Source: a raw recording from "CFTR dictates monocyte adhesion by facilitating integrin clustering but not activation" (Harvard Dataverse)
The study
The authors ask how CFTR, the channel mutated in cystic fibrosis, bears on monocyte adhesion and on integrins. The flow-chamber recordings cover three experiment days, with or without the chemokine CCL2 and with 0, 10 or 50 µM CFTR inhibitor.

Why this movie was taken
It is one of many short fields collected to compare conditions; nobody chose it for what it shows. Here there is no CCL2 (inferred from the folder label) and 50 µM inhibitor (compound and timing not recorded). The monocytes' source is not recorded for this assay; other folders use human blood monocytes. The paper describes a chamber coated with P-selectin and ICAM-1. Image: transmitted light with DIC-like relief, no fluorescence; integrins are not labelled. Dark bands at top or bottom appear to be channel walls. Flow runs right to left (inferred from motion); shear stress and time since perfusion began are unknown. 30 raw frames, 0.1 s apart (inferred), 0 to 2.9 s; about 0.97 µm per pixel (inferred). No registration or shading correction. 'Adherence' names the assay, not each cell's behaviour.

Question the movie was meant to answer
How do monocytes in this field behave on the coated surface under flow, for comparison with other inhibitor and CCL2 conditions?

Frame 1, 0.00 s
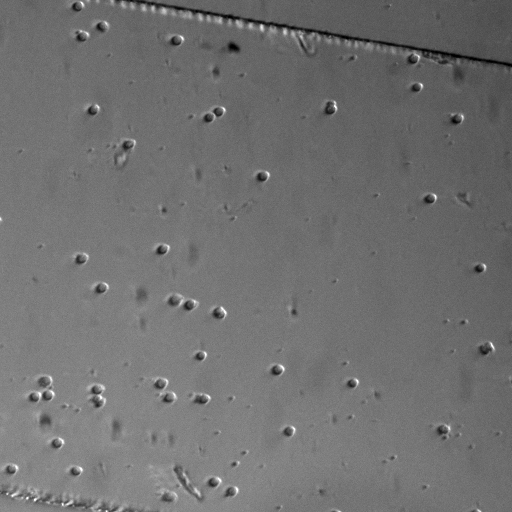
Monocytes leave the blood by capture and then arrest, and this chamber reduces that process to two ligands. P-selectin binds PSGL-1 on the monocyte through fast, force-bearing bonds that in other work let cells tether and roll. ICAM-1 binds the β2 integrins LFA-1 and Mac-1, which hold firmly only once they shift from a bent, low-affinity shape to an extended one. Chemokines such as CCL2 normally trigger that shift through G-protein signalling. CCL2 is absent here, so firm arrest would have to come from basal integrin activity, from signalling through PSGL-1, or from an effect of the CFTR inhibitor; this field alone cannot separate these.

About forty monocytes lie scattered between the channel walls, most of them single, with several touching pairs and small clusters. Nearly all are compact and round, without broad lamellipodia, so they have not visibly spread or polarised for crawling. Their sharp relief places them near the coated surface, but one frame cannot tell rolling from arrest or slow drift. The much smaller bodies among them are probably platelets or cell fragments. The next frames will test the bonds: selectin-held cells should creep downstream, integrin-arrested cells should stay put, and unbound cells should sweep past.

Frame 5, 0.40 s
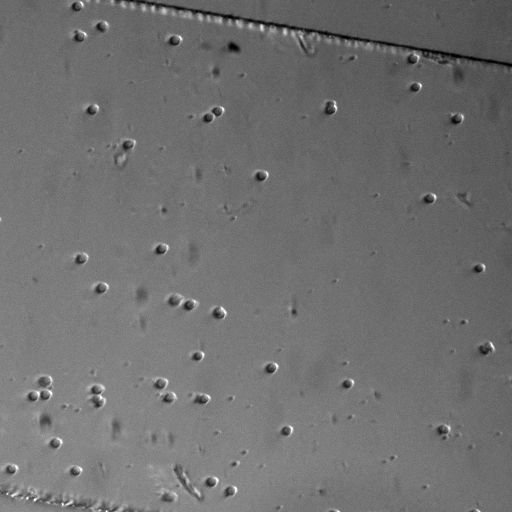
Selectin-type rolling and firm holding now coexist in this field, so the surface bonds differ from cell to cell. Roughly twenty monocytes creep downstream, most of them by only 1–2 µm, while nearly as many, including most clustered ones, keep their positions. The fastest, near the middle of the lower half, covers a little over a third of a cell diameter (about 6 µm) in 0.4 s, and nearly half of that comes as one jump between 0.1 and 0.2 s. Another to its upstream side moves nearly as far. Such slow, uneven advance fits P-selectin–PSGL-1 bonds breaking at the trailing edge as new ones form ahead, although cell rotation is not resolved.

Two neighbouring cells near the downstream end advance by similar amounts while the monocyte just beside them stays put, so local flow or drift of the field cannot explain the difference. The stationary cells may be held by β2 integrins on ICAM-1, but 0.4 s is too short to separate arrest from a pause in rolling. None visibly spreads.

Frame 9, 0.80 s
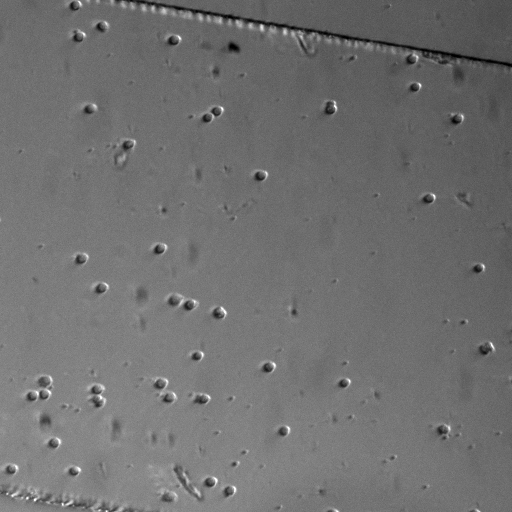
The same split in bond behaviour persists, so at least part of it lasts longer than a momentary pause. The three fastest monocytes, all single, round cells in the lower half, each advance about a fifth of a cell diameter (roughly 3 µm) in 0.4 s. They do so in small successive steps, without repeating the earlier large jump. This suggests that several PSGL-1–P-selectin bonds share the load, so that losing one lets the cell slip only briefly before others take up the strain.

The unbound state also shows itself. Two bodies about as wide as a monocyte, probably free cells, cross the upper half as faint streaks between 0.4 and 0.6 s, travelling at least 3–5 mm/s along the channel. Selectin bonds therefore slow the rollers about a thousandfold, and neither passing body is caught.

Many monocytes have now held position for 0.8 s, including several larger, irregular cells and some round single ones. Weak β2-integrin binding to ICAM-1 could hold them, but so could denser selectin bonds or nonspecific sticking. In the downstream trio, two cells still creep while their neighbour stays fixed. I see no monocyte detach or newly attach, and none spreads.

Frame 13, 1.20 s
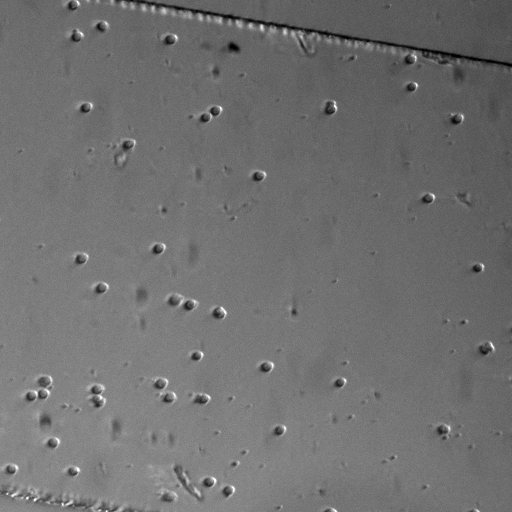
Rolling monocytes now show a clearer stop-and-go rhythm, which points to bond turnover setting much of their pace. In the lower-half group, the roller nearest the lower wall covers about a quarter of a diameter (4 µm), most of it between 0.8 and 1.0 s, then almost stalls. The roller upstream of it covers as much, fastest between 0.9 and 1.1 s, while a third, farther from the wall, creeps half as far and more evenly. Such unequal timing probably reflects chance changes in how many PSGL-1–P-selectin bonds hold each cell. About half the rollers, on both sides of the channel, do step unusually far just before 1.0 s, so a brief rise in flow may have loaded many bonds together; the coincidence is only marginally beyond chance.

Three single cells in the upper half now nearly match the fastest rollers, each moving about a fifth of a diameter, so faster rolling is not confined to one part of the channel. A touching pair in the upper half also creeps downstream. The cells that had held firm, including those in the central row, remain fixed through 1.2 s. That strengthens the case for stable holding without identifying integrins as the cause. No monocyte visibly detaches, spreads or is caught from the flow.

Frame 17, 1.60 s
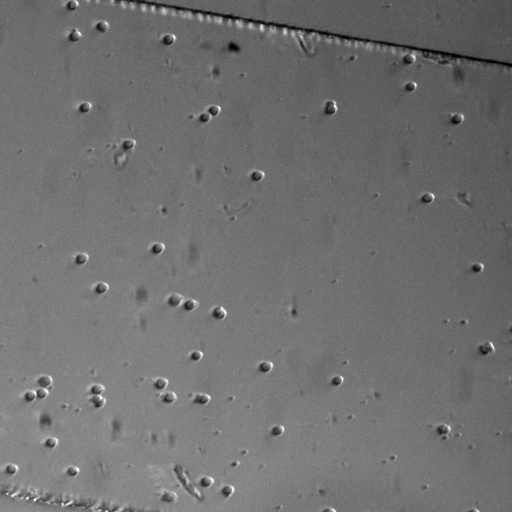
Rolling and stable holding continue side by side, and the rollers again differ in timing. The single round cell farthest upstream in the lower-half rolling group covers about a fifth of a diameter, roughly 7 µm/s if the inferred scale and timing hold. It drifts across the channel as well as downstream, more than the wall's tilt would explain. Probably bonds off-centre under the cell make it pivot as others let go, although an uneven coating or local flow could also deflect it. The cell beside the elongated debris near the lower wall advances as far.

The roller nearest the lower wall in that group barely moves until 1.3 s, then slips forward, so its slow phase was a pause rather than arrest. Several upper-half rollers advance less than before, but none has clearly stopped.

The central row and the larger irregular cells stay put, now for 1.6 s. The downstream pair still creeps past its fixed neighbour. No roller has visibly converted to lasting arrest or spread, so there is no direct sign of β2-integrin activation during this interval.

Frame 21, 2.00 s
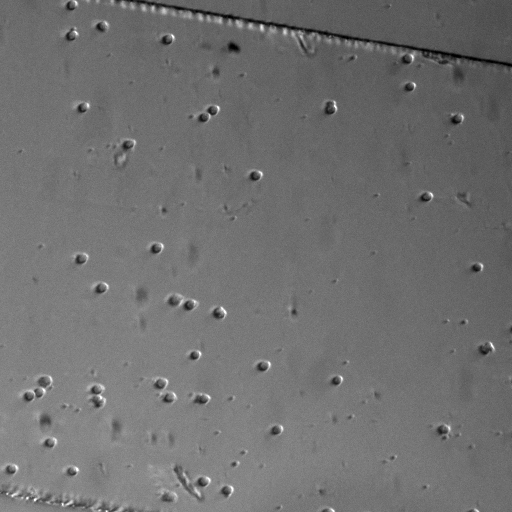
Load is still passing unevenly from bond to bond, and fast and slow phases have changed hands among the rollers. The upstream lower-half roller that led the last interval now barely advances, while the one near the middle of the lower half, nearly still before, covers about an eighth of a diameter. A single monocyte at the downstream end of the upper half and another beside the elongated debris near the lower wall each cover about a fifth. This exchange fits small, fluctuating numbers of PSGL-1–P-selectin bonds better than a fixed fast or slow identity for each cell.

In the downstream trio, the moving cell nearer the fixed monocyte advances farther than its partner and closes up on it. The two are not travelling as a rigid pair; each probably answers to its own surface bonds.

At 1.9–2.0 s another faint streak, probably a free monocyte, crosses mid-channel at 3 mm/s or more and is not caught, so contact with the coated surface does not always yield a holding bond, or this cell passes too high to touch it.

The central row and the larger irregular cells have held for 2.0 s. The upstream roller's stall is too short to call arrest, and no monocyte visibly spreads or detaches.

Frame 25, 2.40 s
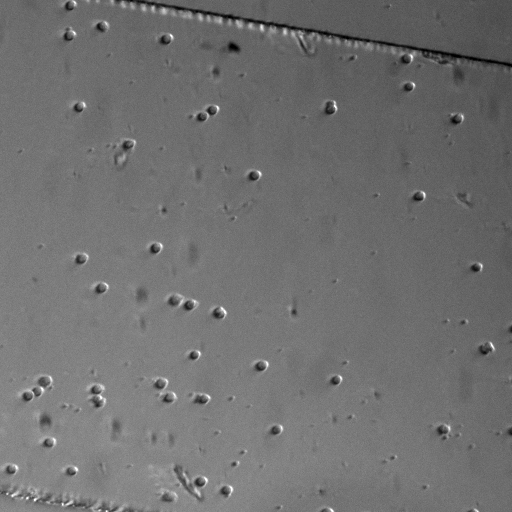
One monocyte now shows the whole cycle of losing and regaining its grip. The single round cell in the upstream upper half creeps less than 1 µm between 2.0 and 2.2 s, then lurches about 6 µm, two fifths of a diameter, downstream. At 2.3 s it appears doubled, caught at both positions in one exposure, so the jump took less than 0.1 s; by 2.4 s it is a single cell again, about 1 µm past where it landed. Probably a load-bearing tether or the last few PSGL-1–P-selectin bonds failed, flow carried it forward, and new bonds or a remaining stretched tether caught it; mouse neutrophils on P-selectin make such microjumps when one tether breaks [PMC4928115]. The stop reveals recapture, not integrin arrest.

Near the downstream end, another upper-half cell advances about a quarter of a diameter, fastest between 2.1 and 2.2 s, a second fast spell after its slip near 0.9 s. Two creeping trio members still move, while the central row and larger irregular cells hold through 2.4 s. Two bodies are edging in at the upstream edge, one emerging since about 1.1 s and one first visible at 2.2 s; both are probably rolling cells. None visibly spreads.

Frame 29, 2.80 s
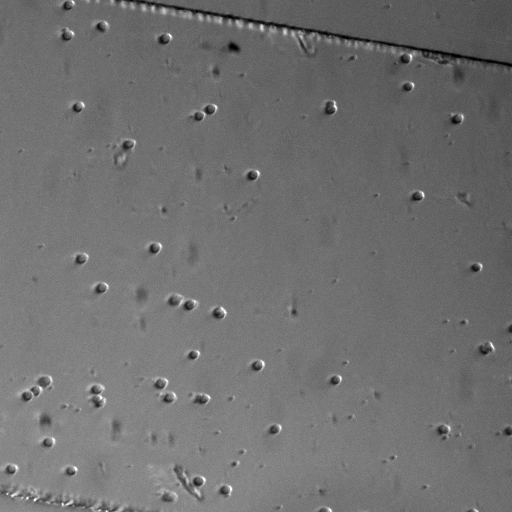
Bond turnover keeps the rollers moving at their usual pace: no monocyte lurches in this interval, and most mobile cells creep only about 1 µm. The cell that was recaptured after its jump also barely advances, so its new bonds are bearing load. That does not yet amount to arrest. The roller near the middle of the lower half moves fastest, about a quarter of a diameter in small successive slips, probably because PSGL-1–P-selectin bonds are replaced about as fast as they fail.

The upper-half touching pair, which had kept its spacing almost constant, speeds up, the upstream cell first. The downstream cell then goes a little farther, about 3 µm against just over 2, and the two draw slightly apart. Their long shared pace suggests that contact or neighbouring flow had linked their motion; the separation shows that the link was not rigid.

One of the bodies at the upstream edge, well inside the channel, emerges far enough to look like a small round monocyte. It enters at about the pace of the faster rollers, as if already rolling, so this is not a visible fresh capture. The central row and larger irregular cells have held for 2.8 s without spreading; their stability still does not identify integrins as the cause.

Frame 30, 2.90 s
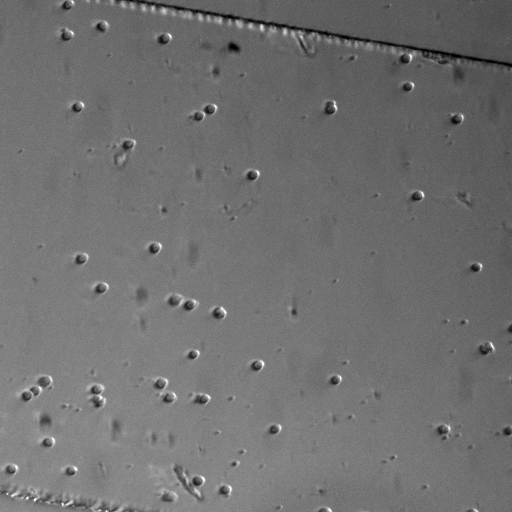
Neither the bonds of the rolling monocytes nor those of the stationary ones visibly change state in this last 0.1 s. The rollers, including the two moving members of the downstream trio and the cell beside the elongated debris, shift by about 0.1–0.7 µm, which is their ordinary pace, so I would not read pauses or slips into a single step. No monocyte lurches, detaches or spreads. The small cell entering at the upstream edge edges in slightly further.

Over 2.9 s, this field shows slow, uneven rolling beside stable holding, without added CCL2 and with inhibitor. P-selectin–PSGL-1 bond turnover probably explains the rolling. The holding cells could be using basally active β2 integrins on ICAM-1, but dense selectin bonds or nonspecific sticking remain possible. Any effect of CFTR inhibition must come from comparison with other fields and longer tracking.

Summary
Monocytes under flow slow down on P-selectin through short-lived PSGL-1 bonds. They stop firmly when activated β2 integrins grip ICAM-1. Comparing the first and last frames (0.00 and 2.90 s), about forty monocytes divide roughly evenly into movers and holders.

The movers advance about 4 to 20 µm, or roughly 1 to 7 µm/s (median about 3), and their pace as a group does not clearly fall. Individual cells are uneven. The leading lower-half rollers advance by slips and pauses. One upstream upper-half cell creeps until 2.2 s, jumps about two fifths of a diameter by 2.3–2.4 s, and is held again. Bond turnover probably explains this, though a small shared surge just before 1.0 s hints that flow may also fluctuate. The holders stay fixed throughout, and none spreads. At least three bodies, probably unbound monocytes, cross as faint streaks at 3–5 mm/s or more (0.4–0.6 and 1.9–2.0 s), about a thousand times faster than the rollers, and none is caught. No monocyte visibly detaches into the flow or converts to lasting arrest. Two slow bodies enter at the upstream edge, one from about 1.1 s and one from 2.2 s.

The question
The movie answers the question partly. It shows clearly that about half the monocytes creep unevenly downstream, consistent with selectin-mediated rolling, while the rest hold position and a few free cells pass uncaught. The 0.00, 0.80, 1.60, 2.40 and 2.90 s frames show the creeping and holding, and 2.3 to 2.4 s shows slip and recapture.

It does not show what holds the stationary cells, since integrins are unlabelled and 2.9 s is too short to separate durable arrest from long pauses. In neutrophils, P-selectin alone can extend β2 integrins near bound PSGL-1 within a second [PMC9692129], so the lack of CCL2 does not rule integrins out. Capture efficiency and resistance to detachment cannot be judged, because most cells were already on the surface and shear is unknown. As a rough comparison of single fields, about half the tracked cells also move in another inhibitor field without CCL2 (30 of 63), and about 31 of 49 without inhibitor or CCL2, but only 6 of 65 move in each of two CCL2 fields, one with and one without inhibitor. CCL2 therefore goes with more holding, while an inhibitor effect is not evident; one or two fields per condition cannot settle either.

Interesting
1. The larger, irregular monocytes all hold, while nearly all movers are compact and round; many holders are round too. Shape may mark prior activation, a different monocyte subset, or damaged cells that stick nonspecifically. I am moderately sure of the association and unsure of its cause. Subset and viability dyes, with β2-blocking antibody or EDTA, would test it.

2. In the downstream trio, cells roll within about a diameter of a fixed neighbour. This favours differences between cells over broad coating patches, though micron-scale patches remain possible. I am fairly sure of the motion. Imaging labelled P-selectin and ICAM-1, and tracking successive cells over the same spots, would separate these.

3. One upper-half roller near the downstream end carries a small bump that shifts from its leading shoulder toward its trailing side by about 1.9 s and then forward again. That looks more like rocking or pivoting on its bonds than one steady turn. The bump could be an attached platelet, which might add adhesion, or a surface bleb. I am fairly sure of the shift and unsure of its identity. CD41 labelling and faster, higher-magnification imaging would decide.

